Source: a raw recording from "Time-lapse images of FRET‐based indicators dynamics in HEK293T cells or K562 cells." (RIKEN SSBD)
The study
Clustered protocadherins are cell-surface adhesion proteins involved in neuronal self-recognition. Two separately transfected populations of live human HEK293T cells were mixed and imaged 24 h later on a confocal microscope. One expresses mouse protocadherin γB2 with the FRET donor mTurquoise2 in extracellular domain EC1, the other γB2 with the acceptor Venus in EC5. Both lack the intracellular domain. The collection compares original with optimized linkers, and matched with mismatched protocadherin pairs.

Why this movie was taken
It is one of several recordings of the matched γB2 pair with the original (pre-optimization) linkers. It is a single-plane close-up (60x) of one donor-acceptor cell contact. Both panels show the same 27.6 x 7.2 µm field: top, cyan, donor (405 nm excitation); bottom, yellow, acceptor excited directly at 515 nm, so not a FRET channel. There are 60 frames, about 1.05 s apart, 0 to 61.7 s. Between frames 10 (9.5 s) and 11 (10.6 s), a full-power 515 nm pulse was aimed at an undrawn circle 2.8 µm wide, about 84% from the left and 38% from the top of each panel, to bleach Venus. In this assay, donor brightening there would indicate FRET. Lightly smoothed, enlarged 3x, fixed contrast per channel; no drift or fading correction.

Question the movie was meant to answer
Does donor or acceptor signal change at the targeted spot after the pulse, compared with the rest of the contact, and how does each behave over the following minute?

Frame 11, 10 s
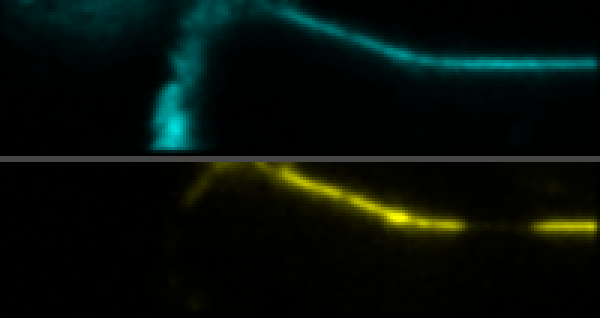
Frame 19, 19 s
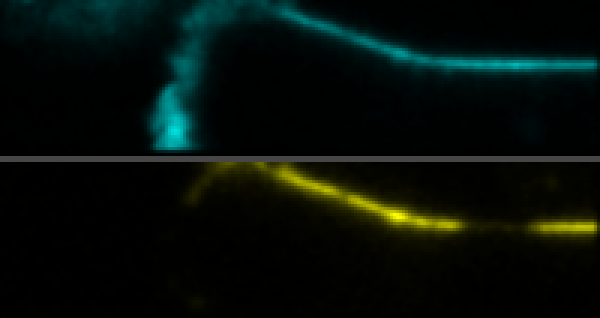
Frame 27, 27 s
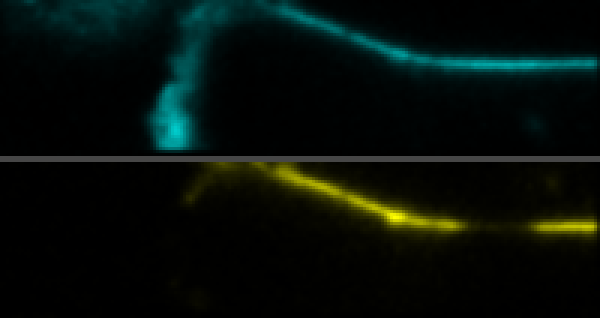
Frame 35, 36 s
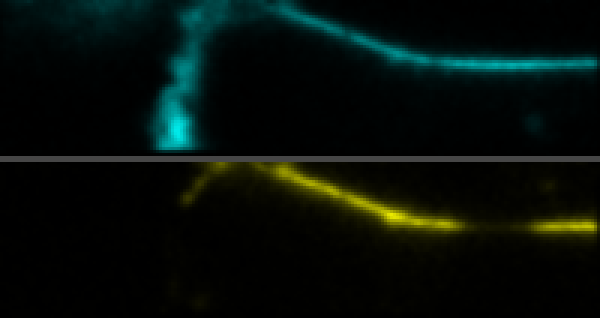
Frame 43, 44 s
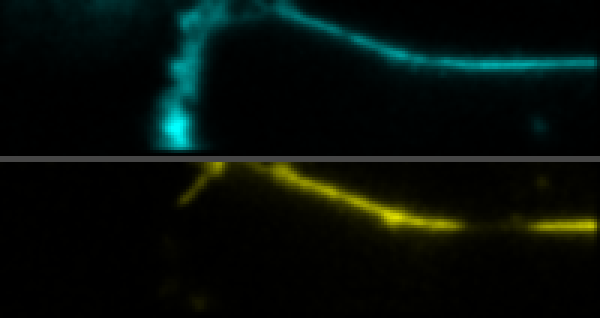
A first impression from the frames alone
Tail-less acceptor γB2 is almost immobile in the contact for 51 s. The Venus gap is about 3.6-3.8 µm wide throughout and only a faint trace crosses it, although donor γB2 runs through it unbroken. Freely diffusing membrane proteins (about 0.1 µm²/s or faster in other systems) would have visibly blurred or refilled it. The intracellular domain is absent, so the restraint need not come through the cytoplasmic tail. Trans binding combined with cis assembly may be enough (inference). Crowding is the main alternative.

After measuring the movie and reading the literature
Tail-less protocadherin barely moves along the cell contact
In 6 of 6 bleached cell contacts, a protocadherin lacking the part that reaches inside the cell mostly failed to move back into the bleached gap within 50 seconds; what holds it there was not tested.

Not tested, and not testable here: whether γB2 moves faster on free membrane, with a mismatched partner, with its binding faces mutated, or with its tail. The cause below is therefore inferred.

Clustered protocadherins join neuronal membranes through their outer domains. Classical cadherins are usually held still at junctions with help from a tail that reaches the actin skeleton. Here both partners lack the tail, so the bleached gap shows how still the rest of the molecule can be.

The observation stands in 6 of 6 contacts opened. In the main movie Venus at the gap centre falls to 8% and ends at 14%, or 17% after fading correction. That is about 9% of the lost signal, over half of it in the first four seconds; the other five recover 5-13%. Some mobile protein may have exchanged before the first image, but final signal is only 15-27% of the starting level, so at least about 73% was not replaced. The main gap stays 3.57-3.66 µm wide, with edges blurring as if diffusion were 0.0014 µm²/s; the six fits run from -0.0006 to 0.0018. A fully mobile protein at 0.1 µm²/s should have recovered 57%, a half-mobile one 29%. The edge fit under-reads fast diffusion in that simulation, so the two measures are needed together. Slow movement is not zero: edges broaden in two movies, and the donor patch broadens in two.

Binding is a likely cause. Donor brightens by 12-49% in the bleached stretch in 6 of 6, so trans pairs were present. Near-tailless LI-cadherin in HEK293 contacts moves at 0.12 µm²/s, and E-cadherin without its tail is only about 30% immobile, so a contact alone does not arrest every protein. Tail-less protocadherin γB4 builds an ordered array between HEK293T cells, which would predict this result. But that order depends on EC5, where Venus sits here, and was not shown for γB2. Crowding, fencing and light damage remain possible. The control against damage, recovery of off-contact acceptor in the same circle, holds in only 2 of 6 movies and is probably intracellular. Lasting donor brightening does not show that donors are fixed.

The source (PMC8593154) uses these bleaches for FRET efficiency; its Fig. 2d caption describes Venus plotted over time, so low recovery is probably visible, but mobility is not discussed. I found no protocadherin FRAP in ten searches; two relevant papers could not be opened. Immobile cadherin junctions are well known; what is left as new is a live bound for a tail-less protocadherin.

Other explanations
1. Crowding or membrane-skeleton fencing of any large membrane protein (0.2). For: a non-binding tail-less E-cadherin is ~31% immobile in junctions. Against: that leaves most of it mobile, and LI-cadherin is mobile; different proteins, so indirect. Not excluded without a free-membrane bleach.
2. Trans binding without cis assembly: inseparable here, inside the 0.65. Donor mobility is unmeasured: a donor exchanging into a stretch of bleached acceptors would also look bright.
3. Light damage or cross-linking by the pulse (0.1). Against: unbleached molecules from the flanks do not enter; off-contact acceptor in the same circle recovers 29-47%, but in only 2 of 6 movies (other2, other5), on a side chosen after looking, and probably intracellular. In the remaining off-line regions raw recovery is about 1-24%, where the pixels are largely halo of the line. Weak control.
4. Low temperature: a possible contributor, imaging temperature unknown; unlikely to give a >30-fold change alone (inference).
5. Limited supply on the short right flank in the main movie: does not explain sharp edges, and other movies have longer flanks.
6. The early 2-7% rise in a few seconds may be a small mobile pool or reversible Venus photophysics; not assigned.

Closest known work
NEAREST: PMC11830823 (opened). γB4 without its intracellular domain forms an ordered zigzag array at HEK293T contacts, 24 h. Same: tail-less γ-protocadherin, same cell line. Differs: EM of frozen cells, no FRAP, other isoform; full-length is not ordered. Left as new: a live mobility bound for a tail-less protocadherin, γB2.
PMC3478510 (opened): LI-cadherin (short tail) FRAP in HEK293 contacts, D 0.12 µm²/s. Same kind of assay and cell line family; opposite outcome. It cites E-cadherin plaques up to 90% immobile or ~0.0007 µm²/s, so the size of the effect is not new for cadherins.
PMC4728362 (opened): E-cadherin FRAP; tail deletion drops immobile fraction from ~60 to ~30% and speeds recovery; cis, trans and tail all needed.
PMC8593154 (opened): source.
PMC5106212 (opened, keyword passages): γB2 structures, no mobility text found.
PMC10544333, PMC4660814, PMC3847041 (opened, no FRAP text matched).
PMC9407605 and PMC11260096 could not be opened; a measurement there cannot be ruled out.

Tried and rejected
Could processing make it? The data are one plane, not a projection. Gaussian smoothing of 0.8 raw pixel (0.11 µm) blurs edges rather than sharpening them; my fits average 5 frames. Black level is clipped at zero for the darkest pixels, but the gap centre lies above it. Background was not subtracted, so halo and, in other2 and other5, intracellular signal inflate the residual and the apparent recovery. Fading was corrected with unbleached contact; in other5 that reference is very short. The movie is a 51 s excerpt, so slower exchange is not addressed.
Rejected: gap filling hidden by fading; a fully mobile pool at D≥0.03; donor persistence as proof that both partners are fixed; edge D as an exact value.
Measurements against or untidy: edge blur grows in main (0.46→0.60) and other2 (0.59→0.73 µm). The donor patch blurs in other2 (0.41→0.70) and other8 (0.43→0.80 µm; width 3.36→3.81), so donors may move or the fit drifts. In other4 donor at the spot falls 1.12→0.95, possibly because that contact end changes. Landmarks holding position in kymographs were judged by eye only.

